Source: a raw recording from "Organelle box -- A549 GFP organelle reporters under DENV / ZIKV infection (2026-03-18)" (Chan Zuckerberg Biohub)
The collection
Live A549 human lung adenocarcinoma cells, each well carrying one of six GFP-tagged organelle markers, were filmed in 3D every 6 h on a spinning-disk confocal in two uninfected wells, one Dengue-virus well and one Zika-virus well, to record organelles and cell form over time with and without infection.

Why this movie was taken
It is one field of an uninfected control well (A5), to be compared with infected wells carrying the same marker. Left panel: GFP-tagged ATP1B3, a plasma membrane marker, as a maximum projection that may not span the whole cell depth; gamma 0.7, and the brightest parts can saturate. Right panel: label-free phase of the same field, one plane, reconstructed from brightfield. Only 4 frames, at 0, 6, 12 and 18 h after the first frame; 0.353 µm per pixel. Cells can move, divide or detach unseen between frames. Contrast is fixed; bleaching, drift and focus are not corrected. Fields of one well may overlap and are not independent replicates. The field was not chosen for what it shows and may be uneventful.

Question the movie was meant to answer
In uninfected cells, what do the distribution and brightness of the ATP1B3 signal, and the shape, number and arrangement of the cells, look like over 18 h, and does any of it change?

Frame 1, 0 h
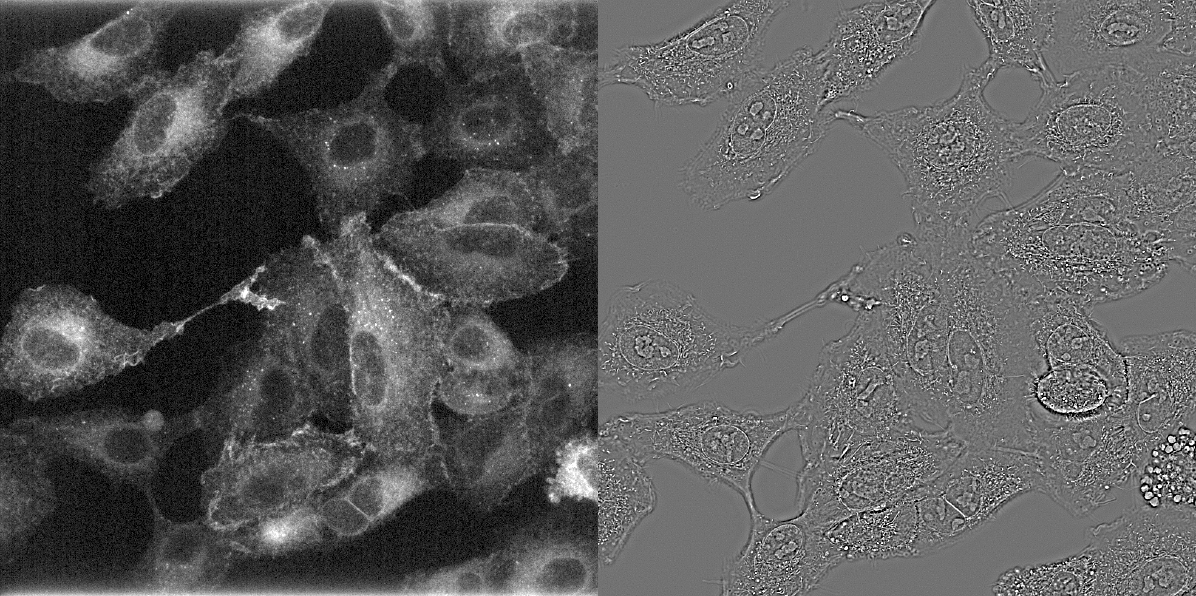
These are A549 cells, a lung adenocarcinoma line of alveolar epithelial origin, growing as a loose, subconfluent sheet in an uninfected well, with about a fifth of the field free of cells. ATP1B3 is the β3 subunit of the Na,K-ATPase. From other work, β subunits assemble with the catalytic α subunit in the ER, and only the pair moves on through the Golgi to the plasma membrane [PMC8192048], where the pump exports three Na⁺ for two K⁺, sustaining ion gradients and cell volume. The four time points will show how much marker distribution and cell arrangement vary without Dengue or Zika virus.

The cells are mostly spread and interphase-like, with clear nuclei and nucleoli in phase. ATP1B3 outlines margins and cell contacts, most strongly where membrane is ruffled or probably stacked in projection. It also forms a perinuclear haze, nuclear rims and scattered puncta, suggesting pools in the ER/Golgi and in endosomes or carriers; without co-markers these remain guesses. Brightness differs between neighbours, so expression or cell thickness is uneven.

One cell at the gap extends a thin, membrane-rich process to the main cluster, either a protrusion or a tether left by migration or division. A compact, refractile cell sits among spread neighbours. A bright cell at the field edge is covered in round, refractile blebs or vesicles, some outlined by ATP1B3, yet a nuclear outline is visible in it; it may be stressed, dying or only thick and poorly spread. Uninfected therefore does not mean uniform.

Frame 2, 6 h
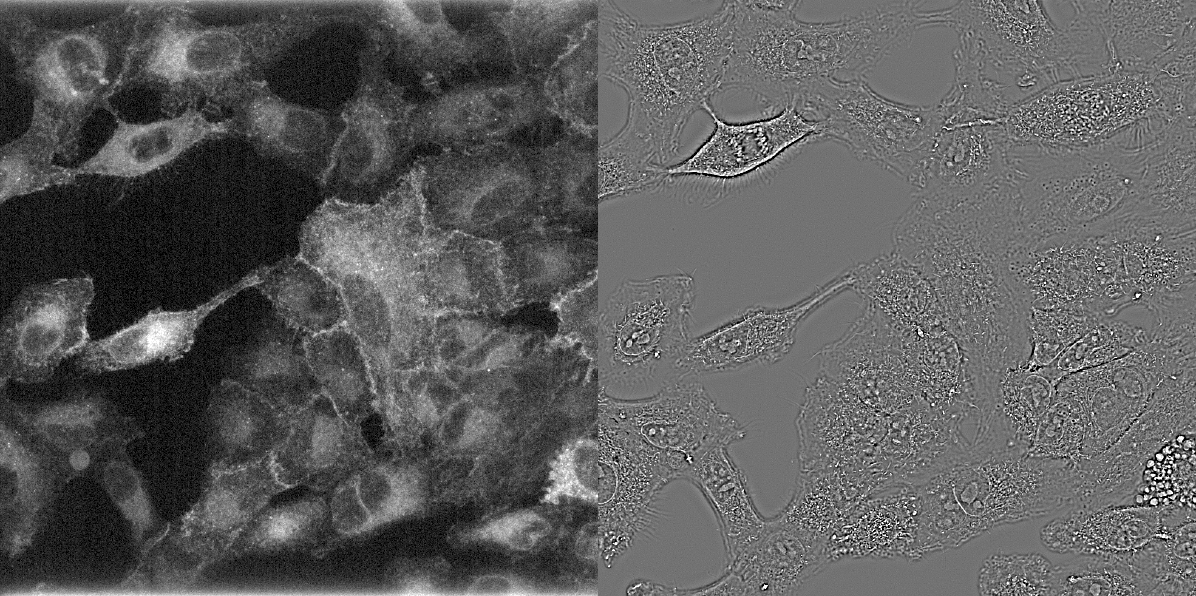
The uninfected cells are migrating, rearranging and proliferating, and the cell-free area has fallen from about 20% to 13% of the field. A spindle-shaped cell bordering the gap is in mitosis: two dense, ragged chromatin masses lie about 8 µm apart along its long axis, each set across that axis, so it is most likely in anaphase, although a prometaphase ring seen side-on could look similar. ATP1B3 is spread evenly through its cytoplasm, lowest over the two masses and without the bright juxtanuclear pool of its neighbours. This fits the Golgi fragmentation and dispersal known from other mitotic cells [PMC8834581]. It has not fully rounded, and fine fibres, probably retraction fibres, still trail from its edge.

Where one cell stood across the gap, two smaller cells now lie side by side, one bridging to the cluster by a thicker process. Division between frames is plausible, but migration could also explain it. That bridging cell's strong juxtanuclear signal suggests ATP1B3 in the Golgi or recycling compartments, perhaps accentuated by its thickness.

A bright cell in the cluster now has a broad, spread edge facing the gap. The compact refractile cell is no longer recognisable; a tight group of small cells lies in its place, so it may have respread or divided. The bleb-covered edge cell has not detached, and its nucleus is still outlined, which fits a living cell.

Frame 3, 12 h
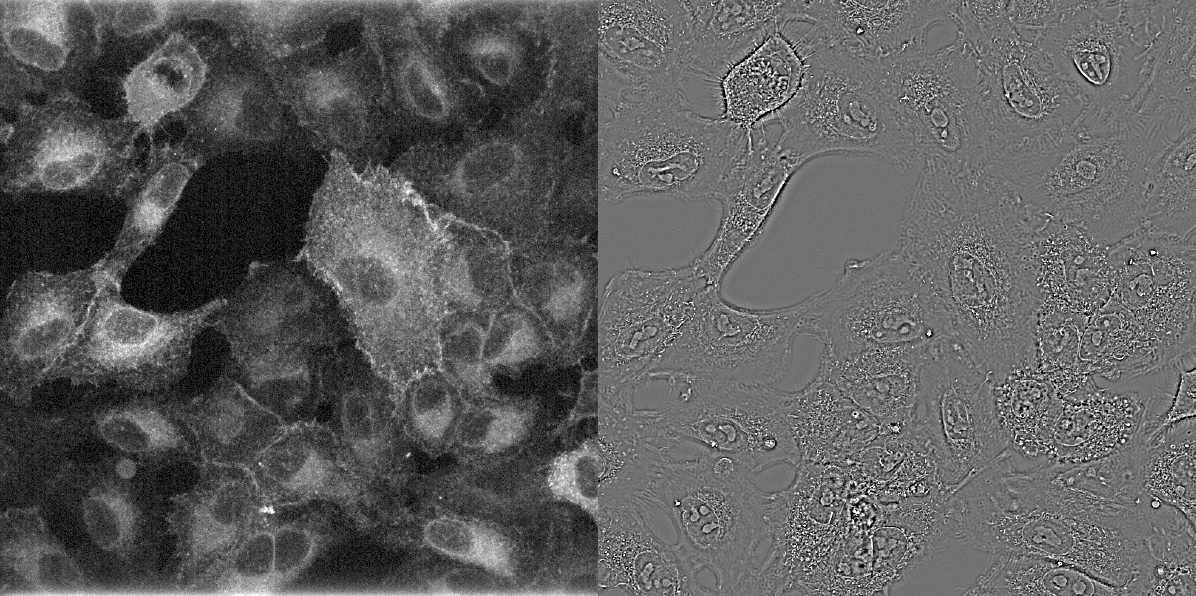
The uninfected cells are closing the gap by migrating and spreading, leaving only about 6% of the field free of cells, and they are still cycling. A slender cell now bridges the open space and splits it in two; its ATP1B3-rich juxtanuclear pool, probably Golgi, lies on the side of the nucleus facing the neighbours across the gap. It could be a daughter of the cell dividing at 6 h or a migrant. The formerly elongated bright cell, if it is the same one, has flattened, shortened its process and redistributed its compact pool around a clear nuclear rim.

The large bright cell has spread into a broad sheet with speckled ATP1B3 and a strong contact line with its neighbours. Near the earlier mitosis, a thick, partly rounded cell has entered mitosis: short, rod-like condensed chromosomes show in phase, ATP1B3 is excluded from the irregular chromosome mass, and curved ATP1B3-bearing membrane still partly encloses it. This suits late prophase or prometaphase, with nuclear-envelope or ER membrane nearby. If the 6 h cell was in anaphase, this is a second, separate division.

The edge cell has lost nearly all its refractile blebs or vesicles; a bright cell with a clear nucleus lies there, so, if it is the same one, it survived. Near the lower edge, a compact, vacuolated body carrying a small, intense ATP1B3 spot has appeared beside a closely paired set of nuclei, perhaps debris or swollen endolysosomes.

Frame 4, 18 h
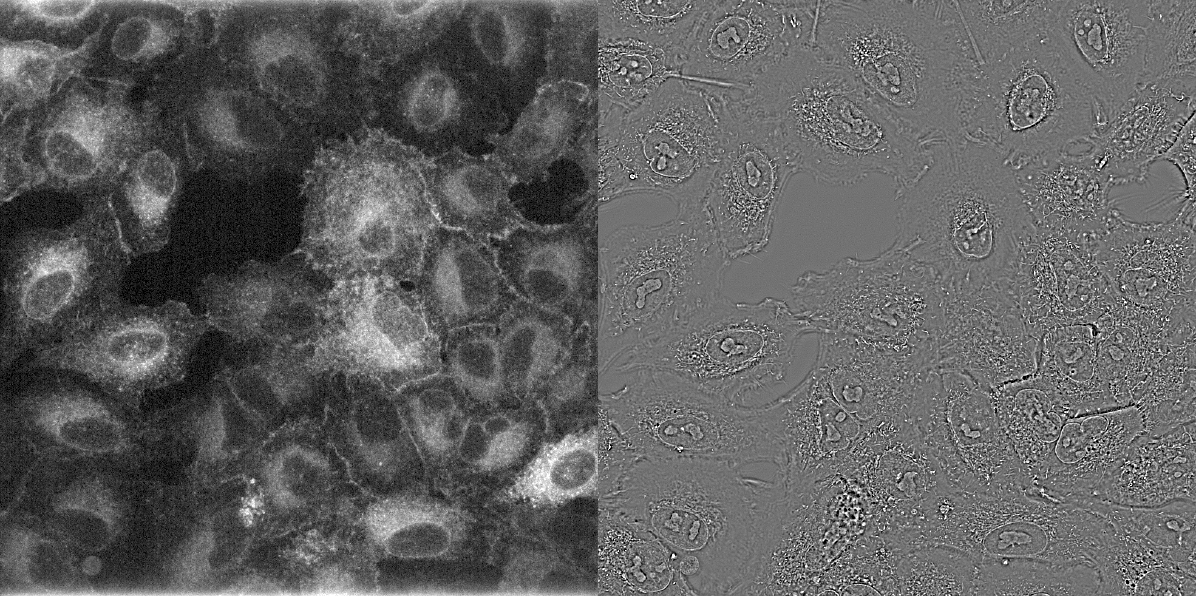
The uninfected cells are still spreading, and at least one has probably divided. Where the broad, bright cell stood, two bright, speckled cells now lie against each other, each with its own nucleus, one clearly smaller than the nucleus seen there before. Together they carry only about a fifth more ATP1B3 signal than that cell did at 12 h, as expected if two sisters shared its marker and grew a little; the smaller-spread one looks brighter mainly because its signal covers less area. The mitosis itself fell between frames.

The slender bridging cell has released its far attachment and broadened, with a blunt margin at the gap. Its juxtanuclear pool stays on the same side of the nucleus, while ATP1B3 now lines a contact beside it. Neighbours have nearly filled the smaller gap; the larger one remains open. Closure is not one-way: across the cluster a new small hole has opened beside a thick-edged cell, crossed by taut fibres that are probably retraction fibres, so a cell there has pulled back. The suspected mitotic cell is no longer visible, consistent with division and respreading, but its daughters cannot be assigned.

The bright edge cell, if the same one, is spread with a clear nucleus, so it looks healthy. Near the lower edge, ATP1B3-bright clumps accompany a larger vacuolated region where the compact body lay, possibly endolysosomes or engulfed debris. Across 18 h, individual cells vary, but margin, contact and perinuclear ATP1B3 persist, and median cell brightness stays within about 6%.

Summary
Uninfected A549 cells migrate, spread and divide while keeping ATP1B3 at their surface. From other work, this β subunit helps deliver the Na,K-ATPase to the plasma membrane, where the pump sustains ion gradients and cell volume. At 0 h the cells form a loose sheet with a wide gap. ATP1B3 marks margins and contacts, along with a probable ER/Golgi haze and puncta. At 6 h a cell bordering the gap is in mitosis, most likely anaphase, with ATP1B3 spread through its cytoplasm, lacking the juxtanuclear pool of its neighbours. At 12 h a second, partly rounded cell nearby shows condensed chromosomes, a slender cell bridges the gap, and the brightest cell has spread into a broad sheet. By 18 h two bright cells lie where it stood, probably sisters. Neighbours have narrowed the gap, the slender cell has let go of its far attachment, and a small new hole has opened where another cell pulled back. A bleb-covered edge cell becomes smooth and spread, if it is the same cell. The marker pattern persists throughout; what changes most is which cells touch and how far each spreads.

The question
The movie answers it partly. In all four frames ATP1B3 lies at margins, contacts and around nuclei. Brightness differs strongly between neighbours, but the median over cell-covered area stays within about 6%, with no trend. Single cells change form as they spread, bridge gaps and divide. The cell-free area shrinks in every interval, from about 20% to 13%, 6% and 3% of the field, and it also shrinks in three other uninfected fields. Nuclei rise from about 30 to nearly 40 by eye, an approximate count because cells overlap and cross the field edge; division and migration both could contribute. One mitosis is seen at 6 h and another at 12 h; the division of the bright cell is inferred. Six-hour gaps prevent secure lineages, and a projection confounds thickness with marker level. One field cannot define the uninfected baseline.

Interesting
First, the two bright neighbours at 18 h may have inherited a high ATP1B3 level from the bright cell at 12 h; their combined signal is only about a fifth above that cell's. If so, expression differences outlast division and could mimic an infection effect. I am moderately sure; filming every 10 minutes and measuring sister pairs would test it.

Second, two closely paired nuclear profiles meet along a thin ATP1B3 line at 0 h, at 6 h in the same place with the line now curved, and probably again at 12 h about 30 µm away. At 0 and 6 h the line ends at the nuclear outlines, and no cell border is seen continuing beyond them, so a binucleate cell or a deeply folded nucleus seems likelier than sisters pressed against a shared membrane. Confidence is moderate at 0 and 6 h and low that the 12 h pair is the same; a DNA stain, lamin and 3D stacks would decide.

Third, a compact, vacuolated body with a small ATP1B3 spot at 12 h lies where ATP1B3-bright clumps and vacuoles appear by 18 h. A cell may have engulfed debris, or its endolysosomes may have swollen. Confidence is low; LAMP1, a pH-sensitive dye and a death marker, filmed at short intervals, would separate these.

